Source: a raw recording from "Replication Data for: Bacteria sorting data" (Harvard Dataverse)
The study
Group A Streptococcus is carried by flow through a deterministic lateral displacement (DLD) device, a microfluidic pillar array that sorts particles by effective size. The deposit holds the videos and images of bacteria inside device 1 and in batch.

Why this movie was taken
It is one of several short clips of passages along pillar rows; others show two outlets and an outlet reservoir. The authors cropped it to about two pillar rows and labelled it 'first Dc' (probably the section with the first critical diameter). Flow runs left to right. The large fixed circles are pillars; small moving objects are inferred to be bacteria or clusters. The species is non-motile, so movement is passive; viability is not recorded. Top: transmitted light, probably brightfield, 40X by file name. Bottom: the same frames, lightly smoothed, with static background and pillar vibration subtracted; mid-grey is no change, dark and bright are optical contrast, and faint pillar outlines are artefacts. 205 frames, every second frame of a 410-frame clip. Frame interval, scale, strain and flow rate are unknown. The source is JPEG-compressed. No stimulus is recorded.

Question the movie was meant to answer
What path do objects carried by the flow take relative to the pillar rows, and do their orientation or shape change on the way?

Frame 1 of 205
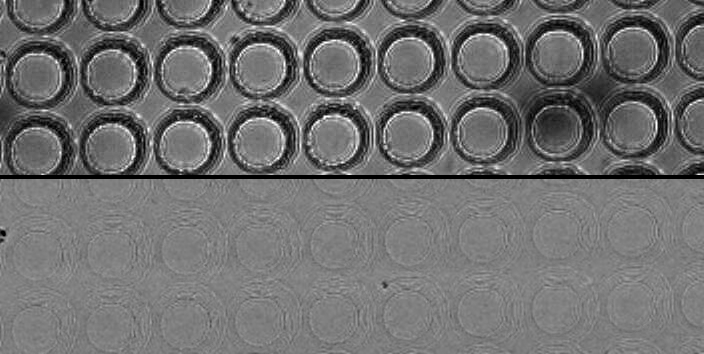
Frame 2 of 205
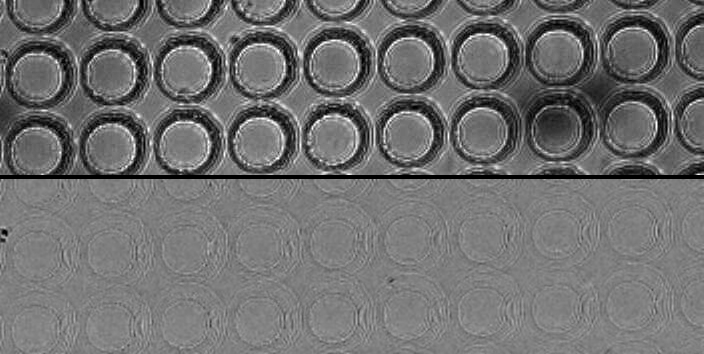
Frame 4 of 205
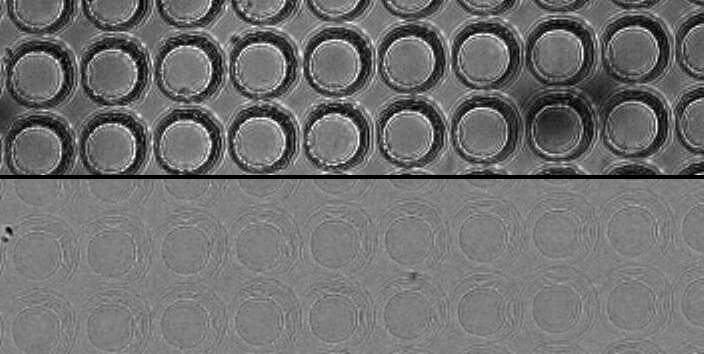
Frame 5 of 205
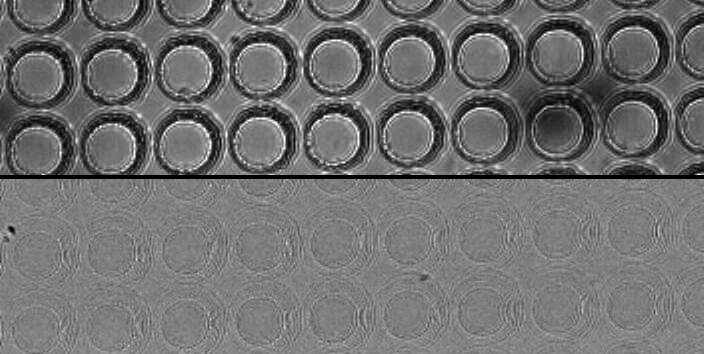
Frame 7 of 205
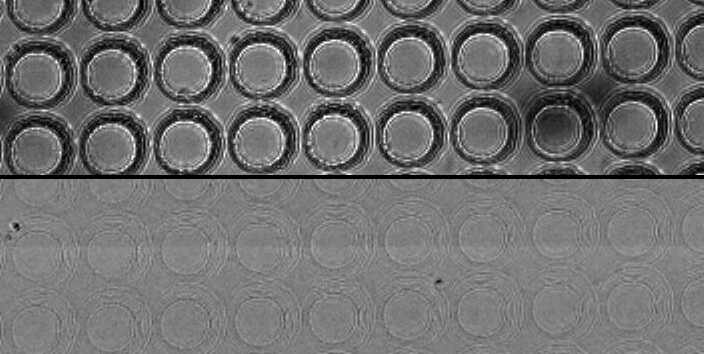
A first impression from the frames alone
Tumbling is locked to posts, not to time: one half-turn per post despite a twofold change in transit time. The notes record the dark lobe alternately leading and trailing over every crest, with a half-turn per post whether the step takes about 15 or 34 frames. During the stall, turning and travel slow together. Established knowledge: in very slow viscous flow, rotation depends on the path, not the speed. Inference: the object settles into a repeating orbit in which it meets each throat nearly lengthwise and each gap nearly crosswise, so its effective size at each post may be reset to the same value. That would be a concrete way for shape to set sorting.

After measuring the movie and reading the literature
Bacterial clump makes a half-turn per pillar
One two-lobed clump of streptococci made about half a turn at each of nine pillars even after its path and pace changed, while elongated clumps passing farther from the pillars in two other clips did not, so this is one case that viscous flow can explain and not a general rule.

The locking claim rests on one object, and the tests it most needs, several clumps at known flow rates or an orientation knocked off and seen to recover, cannot be run on these clips. In the two other scorable clips the half-turn was absent.

What is seen: a clump of Group A Streptococcus with one large and one small lobe is carried past nine pillars of a size sorter. I tracked it in all 205 frames. Net turning is clockwise, 181 degrees per pillar on average, all eight steps between 147 and 204, and the heavy lobe alternately leads and trails at nine of nine crests. Frame skipping and unwrapping cannot create this.

The first reading needs correcting. The slow step is not the same motion at another speed: the clump also drops closer to the line of pillar centres, from 24-25 pixels to 20-23, and its angle midway between pillars shifts from about 138 to 82 degrees. The turn count is kept, the phase is not, so effective size is not reset to one value. Steps also scatter more after the stall. Alignment at the crests is weak evidence because images smear beside pillars.

In a second clip an elongated clump turned about 109 degrees per pillar over four reliable steps. In a third, one seemed to rock, by eye. Both passed farther out. A fourth clip's tracked object was too round.

A two-dimensional viscous-flow model, with an assumed pillar radius, gives an elongated body close to the posts exactly one half-turn per pillar whatever its starting angle, while a sphere turns about 170 to 270 degrees. It predicts slower passage and a phase shift in the observed direction on deeper paths, no locking at the second clip's distance, and little turning farther out. Against it: the clump rides 2-4 pixels higher over the crests than the model that fits, models matched to the crest do not lock, the gap angle is about 50 degrees off, the stall is longer than any modelled passage, and real steps scatter where the model's do not.

So passive viscous rotation is likely, about 90 percent; true locking is about even. Coincidence is the main rival, and pivoting on a pillar is possible. A flow-rate change is undecided, because tracers lie in different lanes.

The source paper could not be found and the record does not mention turning. The nearest paper I opened links red-cell tumbling to array periodicity; another reviews pillars shaped to induce rotation. What is left as new is a counted half-turn per round pillar in one bacterial clump, and a distance threshold that others could test.

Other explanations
(a) Coincidence, no locking: at about 25 px height even a sphere turns -171 to -188, so posts 1-4 alone cannot exclude it; the later deeper path should then give about -230 to -270 at radius 26, and the observed crest steps still average about -179. Depends on assumed radius. About 30%.
(b) Contact, rolling or pivoting on the post face: the stall lies just upstream of post 5, 32.6 px from a post centre. Not separable here. About 15%, and could act together with the favoured cause.
(c) Unwrapping, frame-skipping or optical artefact: the clip keeps every second frame, but the largest reliable step is 53 deg and lobe polarity alternates 9 of 9, so it cannot create the half-turns; it can bias crest angles. About 5%.
(d) Flow-rate change as cause of slow transits: small tracers before and after differ in speed but lie in different lanes; undecided. The flow rate is not recorded.

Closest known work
Nearest: PMC5052630 (opened, passages): red cells in DLD; tumbling versus tank-treading changes their path, and a mismatch between cell motion and the periodic array sets lane-swapping. Same: rotation coupled to the array. Differs: deformable cells; no half-turn-per-post count in the passages read. Left as new: a counted half-turn per round post for one bacterial clump, with phase shifting as the path deepens.
PMC9611947 (opened, passages): review; Jeffery rotation, and I-shaped pillars that induce rotation (Zeming et al., cited). Differs: special pillars, no fixed count for round posts in the passages read.
PMC13118485 (opened, passages): microsphere clusters in DLD, citing earlier bacteria-cluster sorting; outlet statistics, no tumbling in passages read.
PMC8951003 (opened): rod bacteria and minicells in DLD; no match for rotation, tumbling or orientation.
From memory, a lead only: orientation in periodic flow is a circle map that can lock.

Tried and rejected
Automated axis of other2 by absolute contrast: unusable (axis ratio near 1), so rocking is a visual reading. Two-peak lobe detection found no usable lobes in gaps 1-4. Crest angle as proof of lengthwise passage: rejected, pillar-edge smear. Transit change as a flow-rate test: rejected, path changed too. 'Effective size reset to the same value': rejected in its strict form, gap angle shifted about 55 deg. Several modelled geometries (radius 28 with distance 6-7, radius 30, and larger distances) give no half-turn locking.

